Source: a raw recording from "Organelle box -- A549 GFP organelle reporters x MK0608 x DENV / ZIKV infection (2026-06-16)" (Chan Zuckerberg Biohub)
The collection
Live human A549 lung adenocarcinoma cells, each well carrying one GFP organelle marker and one mCherry virus reporter, were filmed uninfected or infected with dengue or Zika virus, with the replication inhibitor MK-0608 or its solvent DMSO. Nobody chose this recording for what it shows.

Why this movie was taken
It is one field of well C3, dengue virus with DMSO (no drug); uninfected and MK-0608 wells are the comparisons. Top left: GFP-tagged G3BP1, a stress granule marker. Top right: label-free phase, one plane. Bottom left: mCherry reporter pAL40, a dengue infection sensor; from general knowledge, such sensors are anchored in the endoplasmic reticulum and move into the nucleus once cut by the viral protease. Bottom right: merge, GFP green, mCherry magenta. Spinning-disk confocal, 0.353 µm per pixel. Four frames, at 0, 6, 12 and 18 h after the first; filming began a few hours after virus was added, dose not given. GFP is a maximum projection that may not span the whole cell depth. Display uses gamma 0.7, and bright parts can saturate; bleaching, drift and focus are uncorrected. Cells can move, divide or detach unseen between frames.

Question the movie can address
Do the distributions of G3BP1 and the sensor change over 18 h in this infected, untreated well, and if so, when and in which cells?

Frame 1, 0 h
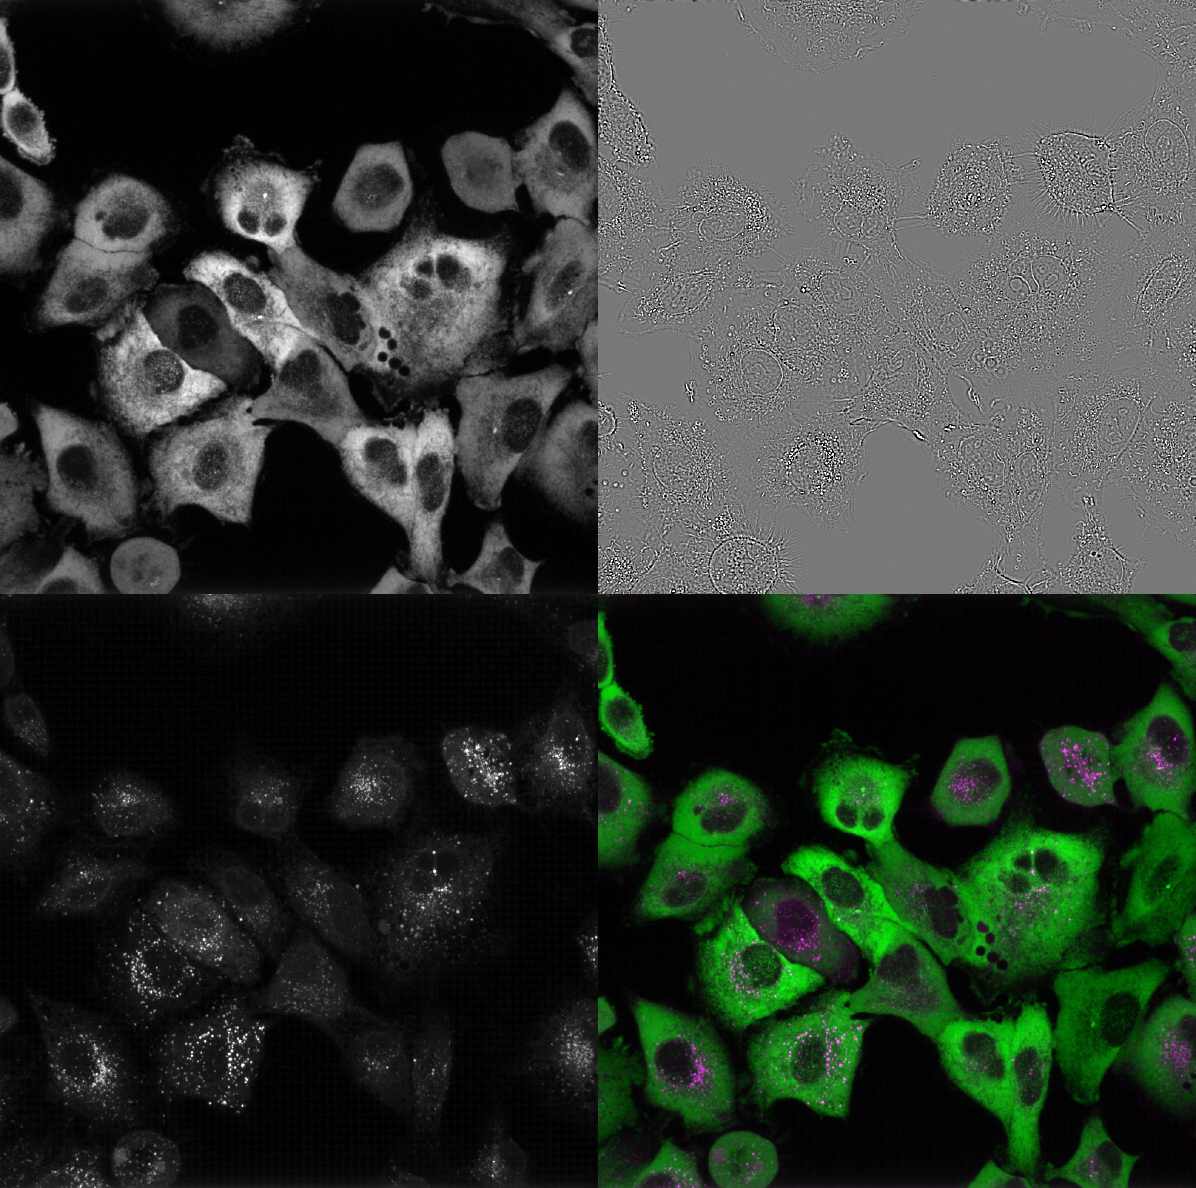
Dengue virus delivers a plus-strand RNA genome that A549 ribosomes translate into a polyprotein. Viral and host proteases cut it, and replication then proceeds on remodelled ER membranes. Two reporters follow this. G3BP1 is an RNA-binding protein, normally dispersed in the cytoplasm, that condenses with stalled mRNAs into stress granules when stress blocks translation initiation. In other work, dengue represses host translation initiation yet prevents these granules [PMC5225315], so infection need not produce them. The sensor should stay at the ER until viral protease releases its mCherry to the nucleus. With only DMSO present, replication is not inhibited.

At this early stage the cells look largely unstressed: G3BP1 fills the cytoplasm and is mostly excluded from nuclei, at levels that vary from cell to cell. A few cells have one or two small bright foci, as uninfected cells do, too sparse to call a stress granule response. The sensor lies mainly in cytoplasmic puncta, often clustered beside the nucleus; these are probably mCherry accumulating in lysosomes. A fainter diffuse pool outlines several nuclei as a rim, as uncut sensor in the ER and nuclear envelope should. No nucleus is clearly filled. The weakly G3BP1-expressing central cell has diffuse mCherry over its nucleus, about one and a half times its cytoplasm, but uninfected cells commonly show as much, so this is no sign of cleavage. Most cells are spread and attached, several with multiple or lobed nuclei; one rounded cell may be entering division.

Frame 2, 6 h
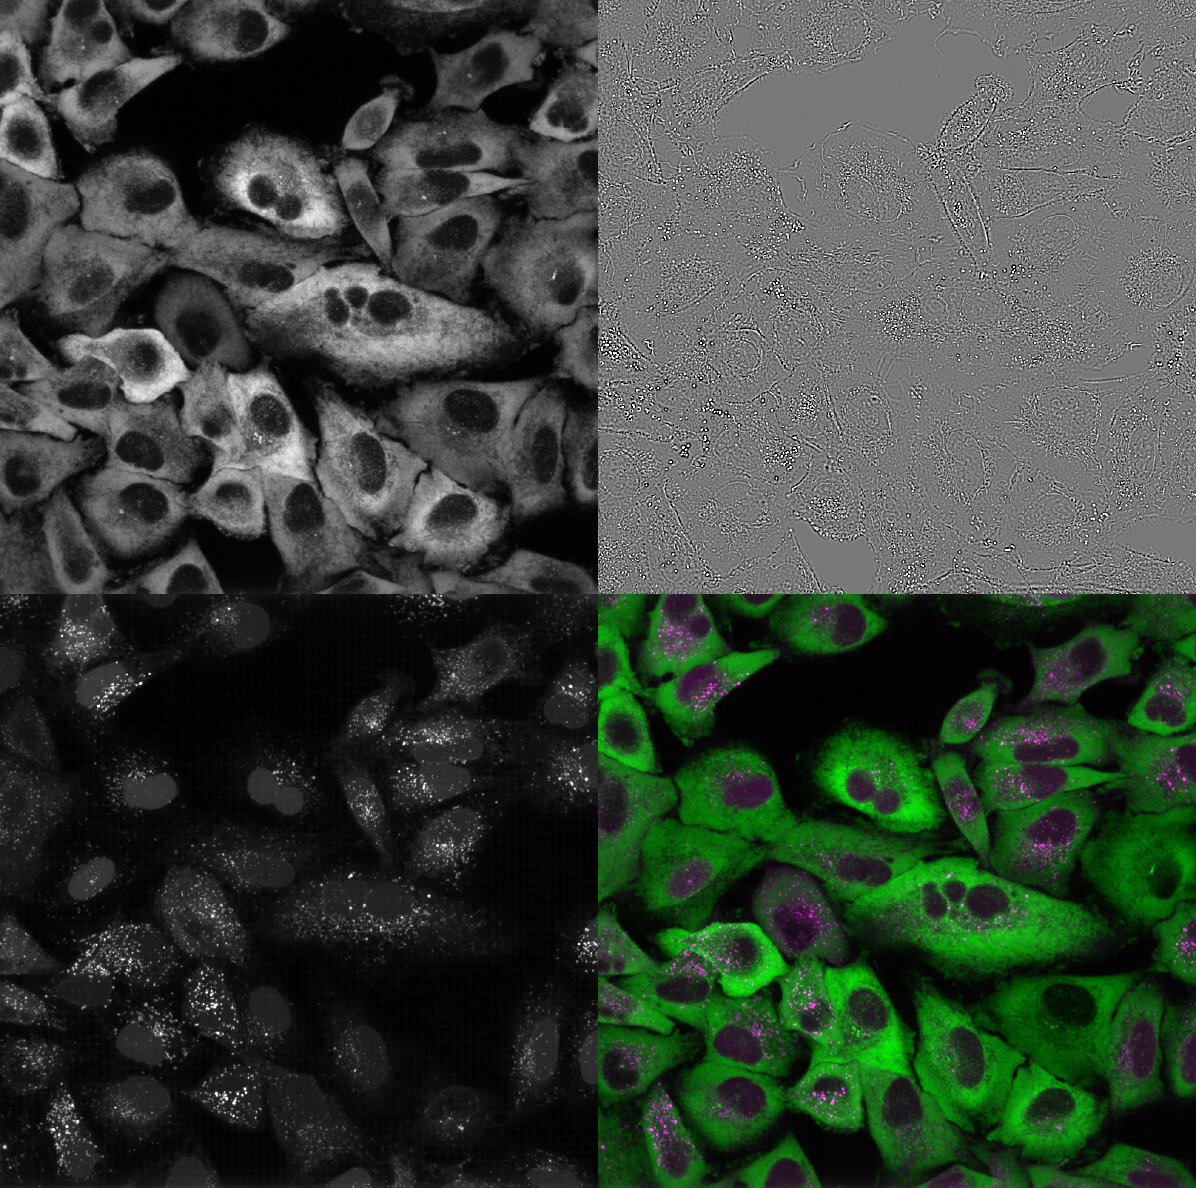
Viral protease has probably become active in many cells during this interval. Sensor mCherry now fills many nuclei smoothly to their edges, including both nuclei of the binucleate cell and, more faintly, those of the multinucleate giant. This fits viral NS2B-NS3 cutting the ER anchor and the freed mCherry being imported. It is an early stage: many fills are still faint, and much diffuse sensor remains in the cytoplasm. Cytoplasmic puncta persist beside these nuclei, as expected if they are a separate, probably lysosomal, pool. Simple leakage of uncut sensor is unlikely, because uninfected cells filmed for as long keep a nuclear rim and gain no such fill.

The response is uneven. One large cell near the lower right still has a dark nucleus ringed by sensor, so it has uncut reporter and is uninfected or at an earlier stage. A larger neighbour has almost no sensor and cannot report either way. The weak-G3BP1 cell still lacks a distinct nuclear fill.

G3BP1 stays dispersed even in cells with sensor-filled nuclei; the few small foci do not amount to a stress granule response. Cells have also filled much of the open space, by migration, spreading and possibly division, so not every cell can be matched across the 6 h gap.

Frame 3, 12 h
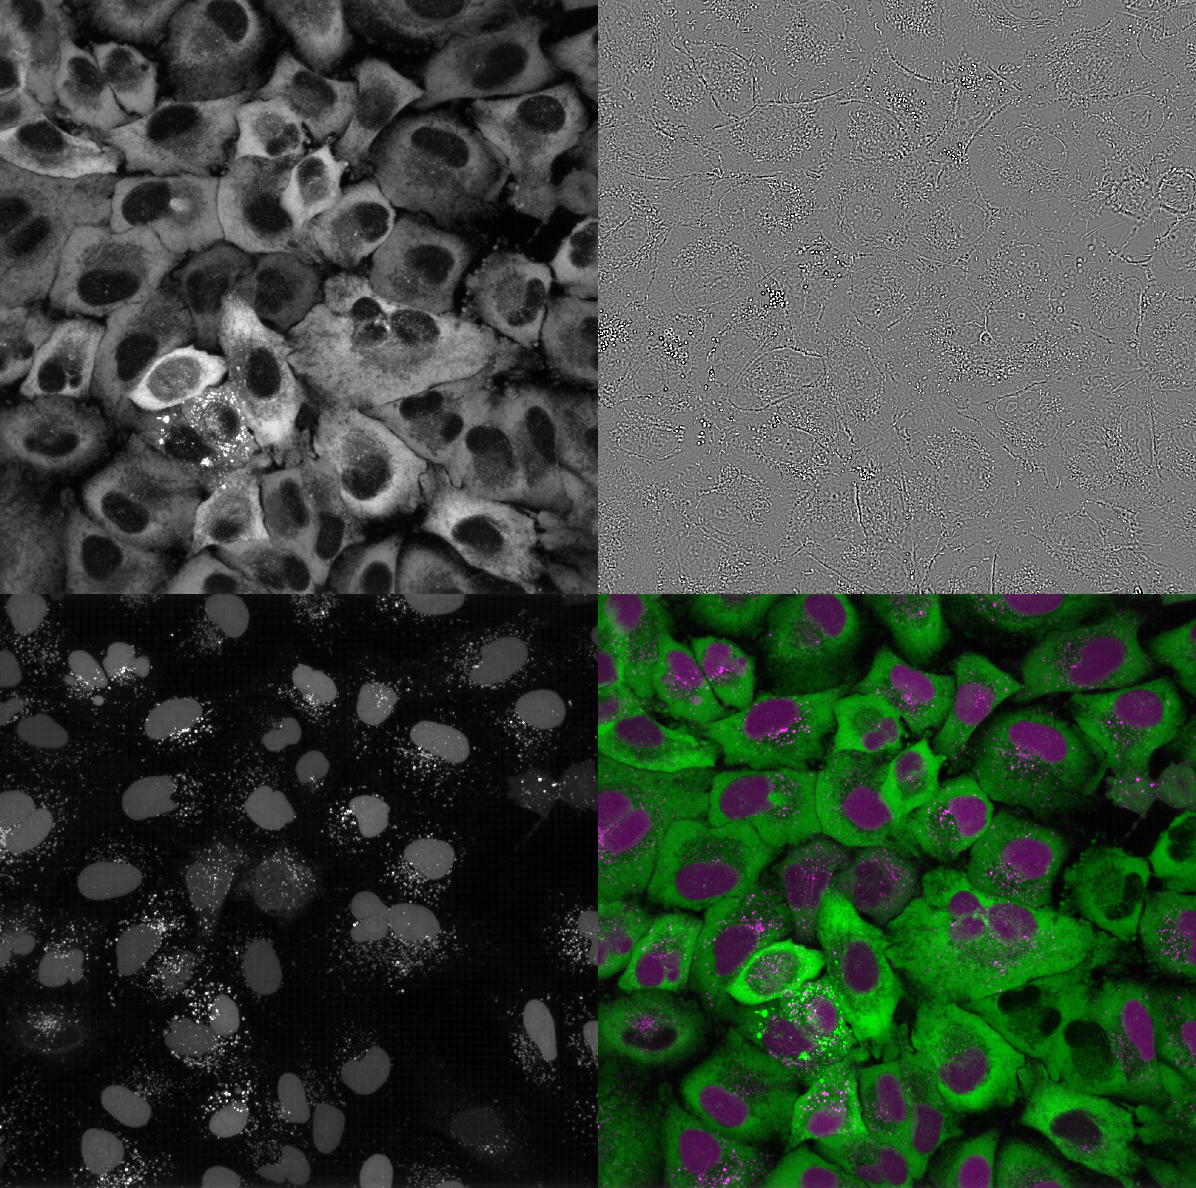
Cleavage of the sensor has probably spread through most of the population: mCherry now fills most nuclei brightly and evenly, about twice as strongly as at 6 h, while the diffuse cytoplasmic pool has fallen by more than half, as expected if viral protease keeps freeing sensor for import. The multinucleate giant, faint at 6 h, now has clearly filled nuclei, and the lower-right cell whose nucleus was dark and rimmed at 6 h has begun to fill faintly. A few cells lag. Two neighbouring weak-G3BP1 cells, possibly daughters of the earlier one, keep much of their sensor in the cytoplasm. Another cell still shows only a rim of uncut sensor, and a few have almost no sensor to report with. Two rounded cells joined at a constriction, with sensor spread through both bodies, have probably just divided.

G3BP1 has condensed into many bright, irregular foci about 1 µm across in one small patch, either a binucleate cell or two overlapping ones, whose nuclei contain sensor. These are probably stress granules from blocked translation initiation, though aggregates in a damaged cell are possible. Most sensor-positive neighbours keep G3BP1 dispersed, so protease activity alone does not predict granules. Active suppression by dengue would fit but is not shown.

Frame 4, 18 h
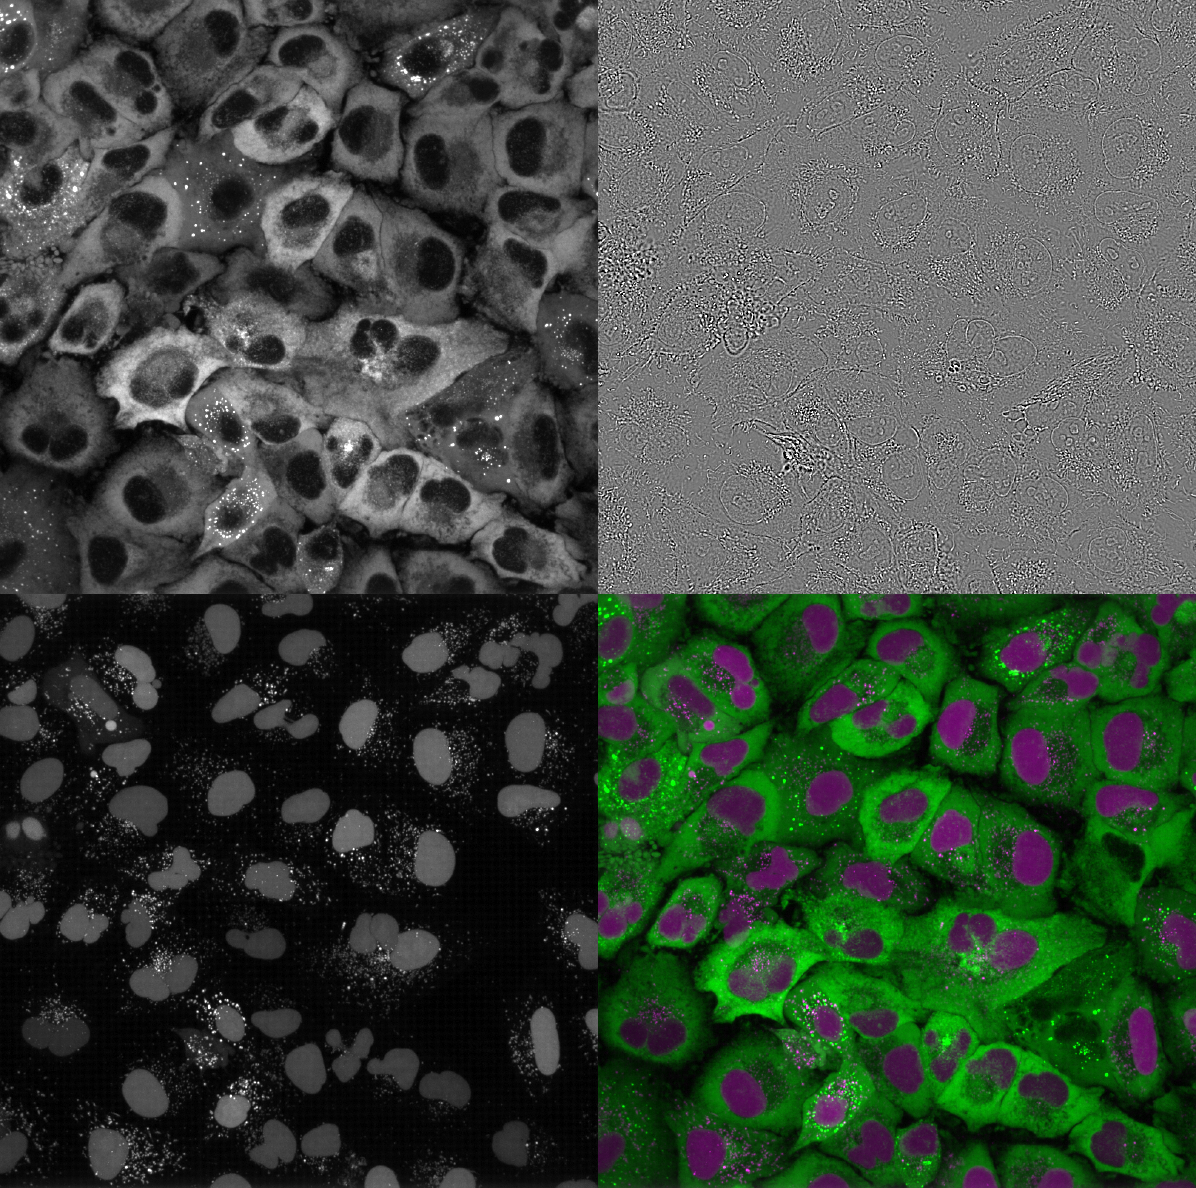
G3BP1 granules, about 1 µm across, now form in roughly ten scattered cells, against one patch at 12 h, so a stress response has probably broken through in more of the population. This does not map where translation is blocked: in other work dengue represses host translation initiation, in A549 cells too, and in Huh7 cells it did so without granules [PMC5225315]. Below that patch, a cell with dispersed G3BP1 and sensor already in its nucleus at 12 h now appears to carry a dense set of foci, suggesting that granules can follow protease activity by hours. Most granule-bearing cells have sensor-filled nuclei, yet most sensor-positive neighbours still keep G3BP1 dispersed. One granule-bearing multinucleate cell has dark nuclei and almost no sensor, as did the cells in that place earlier, so its infection cannot be read.

The two weak-G3BP1 laggards, if matched correctly, now have filled nuclei: cleavage there was delayed, not absent.

The 12 h patch was probably two cells. One still has foci around a sensor-filled nucleus, so its granules persisted or re-formed; the other has shrunk to a rough remnant with sensor spread through it and no clear nucleus, probably dying. Two more rough, blebbed patches in phase nearby have appeared since 12 h, so some cells are probably being lost.

The giant has gathered G3BP1 between its nuclei, and two other multinucleate cells show similar clusters. Dengue-remodelled ER might concentrate it there. Several nuclei look indented, but cells were lobed at the start and uninfected ones are too.

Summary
Dengue-infected A549 cells translate viral RNA into a polyprotein whose protease, NS2B-NS3, should also cut the ER-anchored sensor and free mCherry for nuclear import. At 0 h the sensor lay mostly in cytoplasmic puncta and faint nuclear rims, with no nucleus clearly filled. By 6 h it filled many nuclei, mostly faintly, by 12 h most, and by 18 h nearly all. Median nuclear signal rose about sixfold over 18 h as the diffuse cytoplasmic pool fell to about a quarter. Viral protease activity therefore probably spread through most of the population within the first 12 h, with some cells lagging. A similar sensor in U2OS cells began moving about 8 h after infection [PMC9640912], which fits. Puncta persisted throughout, probably as a separate lysosomal pool.

G3BP1 responded later and in fewer cells. It stayed dispersed at 0 and 6 h apart from sparse foci, condensed into many foci in one patch at 12 h, and did so in roughly ten scattered cells at 18 h. These foci are probably stress granules. Most sensor-positive cells never showed them at the sampled times. That fits dengue suppressing granules, and need not mean their translation was normal, because dengue can repress host initiation without granules [PMC5225315]. The open space closed, but by 18 h one cell of the 12 h patch had collapsed and two other rough, blebbed remnants had appeared.

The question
Yes, both distributions change. The sensor's shift is clear: nuclei are unfilled at 0 h, many filled at 6 h, most at 12 h and nearly all at 18 h. G3BP1's change is clear but patchy, in one patch at 12 h and about ten cells at 18 h. Most of these have sensor-filled nuclei, but one has almost no sensor.

Three comparison fields from two uninfected wells, one with MK-0608, show neither change: nuclear sensor stays flat and no cell fills with G3BP1 foci. A second field of this well repeats both. In one dengue field with MK-0608 the filling came later and reached fewer nuclei, and about two cells had foci at 18 h. Both changes therefore go with infection, and the sensor's with viral replication, though each condition rests on one or two fields per well. "When" is known only to within 6 h, and "in which cells" mostly as snapshots, because few cells can be matched confidently.

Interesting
First, a multinucleate cell with dark nuclei and almost no sensor carries G3BP1 foci at 18 h. Granules there may not require sensor expression; the cell could be infected but unable to report it, or stressed by infected neighbours. The foci are clear, their cause unknown. Staining for dengue NS3, double-stranded RNA, eIF3 and phosphorylated eIF2α would test infection and granule identity.

Second, G3BP1 gathers between the giant's nuclei, faintly at 12 h and more at 18 h, and beside the nuclei of two other multinucleate cells. Dengue is reported to concentrate ER in perinuclear replication compartments [PMC10754076], which might gather G3BP1. I am moderately sure of the gathering. Nuclear indentation is not established: filled nuclei were barely less convex at 18 h than at 12 h, and uninfected cells also have lobed nuclei. NS4B or ER co-imaging would help.

Third, the weak-G3BP1 cells filled their nuclei late. G3BP1 level might affect infection, or these cells were simply infected later. With one possible lineage this is a guess; G3BP1 knockdown or titration, with frequent imaging, would test it.

